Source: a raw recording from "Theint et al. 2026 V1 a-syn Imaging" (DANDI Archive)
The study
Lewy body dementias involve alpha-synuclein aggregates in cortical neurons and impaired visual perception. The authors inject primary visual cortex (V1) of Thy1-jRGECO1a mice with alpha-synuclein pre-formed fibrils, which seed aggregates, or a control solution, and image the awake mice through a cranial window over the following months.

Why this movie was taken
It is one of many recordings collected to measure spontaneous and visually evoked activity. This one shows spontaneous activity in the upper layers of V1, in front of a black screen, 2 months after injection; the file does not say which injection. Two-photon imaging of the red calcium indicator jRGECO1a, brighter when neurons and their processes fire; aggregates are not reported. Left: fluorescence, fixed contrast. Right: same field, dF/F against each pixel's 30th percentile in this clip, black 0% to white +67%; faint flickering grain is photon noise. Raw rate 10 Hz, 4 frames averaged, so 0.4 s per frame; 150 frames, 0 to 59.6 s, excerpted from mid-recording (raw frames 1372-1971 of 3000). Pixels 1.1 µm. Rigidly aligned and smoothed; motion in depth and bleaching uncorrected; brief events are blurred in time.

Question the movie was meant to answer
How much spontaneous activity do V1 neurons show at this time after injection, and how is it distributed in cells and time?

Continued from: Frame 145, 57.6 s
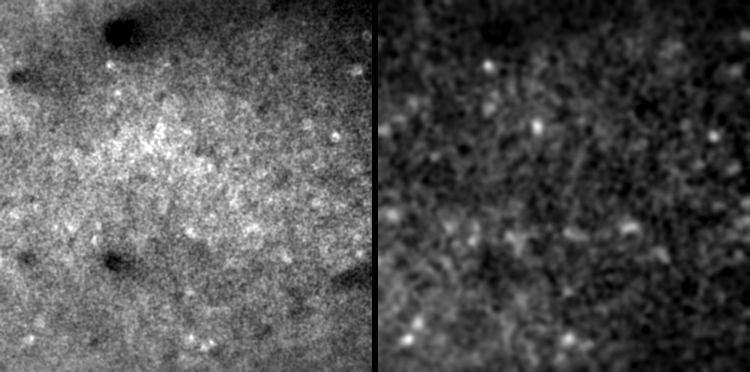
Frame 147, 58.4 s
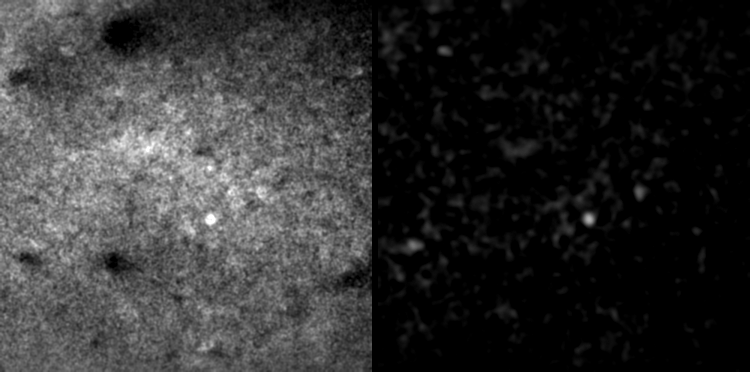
The broad episode breaks down over about 0.8 s, and the network returns to a low in which one central neuron outlasts the rest. That neuron was not evident at 57.6 s but is intense at 58.0 s, as most of the earlier active cells lose their signal. It also fired at 55.2 s, so this is probably a second burst, begun as the shared episode waned. It remains the clearest cell at 58.4 s. A weaker cell on its upper far side follows the same course. In the near-side lower tissue, one of two adjacent cells stays bright through 58.0 s, then is lost within one frame.

Neuropil signal falls in two steps, first most clearly on the lower far side, then almost everywhere, so shared synaptic drive has probably waned while selective input sustains a few cells. The ring-shaped somata dim with the rest of the tissue but keep their contrast against it, so the low and the central cell's appearance are better explained by activity than by movement in depth.

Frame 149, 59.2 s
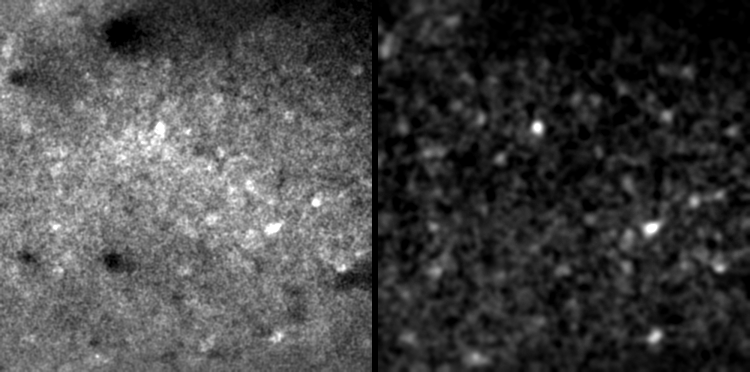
The network reaches the bottom of its low and then restarts with different neurons. The central cell fades in steps, dimmer at 58.8 s and no longer distinct from the raised background at 59.2 s. The resting somata and vessels barely change meanwhile, so this is probably true calcium clearance after the burst.

Within the next 0.4 s, three widely separated neurons become intense: one in the upper central tissue, one on the far side and one near the lower edge. The upper central one had also fired at 57.6 s, so it has burst again within two seconds. A cell beside the edge vessel joins them, and the far-side cell that led at 51.2 s is weakly active. Neuropil signal rises moderately over most of the tissue, most in the lower near-side part and hardly at all in the uppermost part beyond it, so a broad input has probably pushed a few cells to strong bursting. The small dark gap near the centre and the somata keep their usual contrast, so movement in depth is not evident in this rebound.

Across the minute, spontaneous firing stays sparse, passing among changing neurons with intermittent broader episodes.

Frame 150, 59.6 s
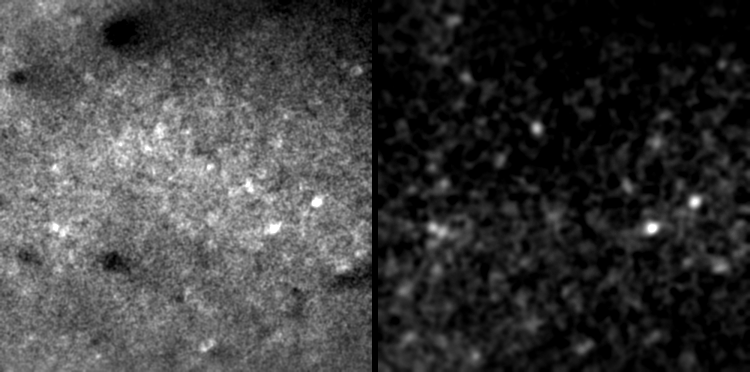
The brief restart narrows to two neurons on the far side as the diffuse activity around them wanes. The far-side cell that became intense at 59.2 s stays intense, probably through continued bursting. A smaller neighbour toward the edge, weakly active then, now reaches similar strength; it is the cell that led the episode at 51.2 s. It rises while neuropil signal falls over most of the tissue, so selective input or its own bursting probably drives it rather than the shared drive.

The upper central neuron dims but remains clear, as expected after a short burst. The lower-edge neuron loses most of its signal in the same 0.4 s, which also fits: with a half-decay of under 0.2 s, jRGECO1a can clear most of a transient in one frame once spiking stops. The cells differ because each stops firing at its own moment. On the near side, two adjacent cells brighten, so firing is still spreading to new neurons as others fall silent.

The clip thus ends as it mostly ran, with a few neurons firing strongly and at different times.

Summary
Excitatory neurons in upper-layer V1 receive recurrent and thalamic input, while inhibition probably keeps most below threshold. When a cell bursts, calcium entry brightens jRGECO1a; clearance then removes about half or more of the signal per 0.4 s frame. The surrounding neuropil pools signal from many dendrites and axons, so it partly reports shared drive.

The network starts near-quiet (0.0 s), then small, changing groups fire. Broader episodes recruit about nine strong cells at 3.6 s, seven to ten at 15.2 s, five at 34.8 s, eight at 40.4 s, seven or eight at 51.2 s and nine at 57.6 s, with neuropil rising alongside. A more regional group fires at 18.4 s. Between them the tissue falls to lows, deepest at 22.4 to 23.6 s, then at 52.8, 28.8 and 46.8 s. Some neurons outlast their group or burst alone (16.8 to 17.6 s), and the clip ends with two strong far-side cells (59.6 s). The resting somata keep nearly the same contrast in the brightest and dimmest frames, so movement in depth is not the main source of the rises and falls, though a brief shift is possible near 20.4 s.

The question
The movie answers this partly. It shows sparse spontaneous activity: typically one to four cells fire strongly at once, none in about a quarter of frames, rising to about nine. Active cells are scattered and the set keeps changing, though some cells return repeatedly. Activity is uneven in time, with near-quiet frames (0.0, 23.6 s), a regional group (18.4 s) and broad episodes (40.4, 51.2 s). Fluorescence shows no net bleaching over the minute.

It does not give firing rates or the fraction of active cells. Averaging blurs brief events, single spikes may be missed, and silent cells are hard to count. With the injection unknown, nothing can be concluded about alpha-synuclein.

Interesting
1. Neuropil and somatic firing are linked but partly separate. More cells fire strongly when neuropil is high (correlation about 0.6), yet neuropil also rises with little strong firing (10.0, 27.2, 42.8 s), while cells fire against quiet neuropil (26.4, 34.0, 36.8 s). Diffuse input may often stay subthreshold, with selective input driving bursts. Confidence is moderate; simultaneous volumetric imaging and labelled thalamic axons could test it.

2. Highs and lows alternate every few seconds, sometimes within about 1 s (33.6 to 34.8 s). They are often patchy (18.4, 47.2, 57.6 s), and neighbouring areas fluctuate together more than distant ones, which favours synaptic activity over a uniform change in signal. This could reflect arousal or cortical state, a guess the movie cannot check. Pupil, running and local field potential recordings, with a calcium-insensitive reference fluorophore, would help.

3. Some neurons and pairs return. One far-edge cell, with a fixed thin process, bursts at 2.4, 9.2, 16.8, 27.6, 32.4 and 55.6 s, and weakly in between; a near-side cell fires at 15.2, 40.8, 48.0 and 51.2 s. Two upper cells fire together at 34.8 and 36.8 s. A few cells may carry much of the activity. Repetition is clear, but a stable active subset is a guess. Tracking cells through the full recording and later sessions would test it.

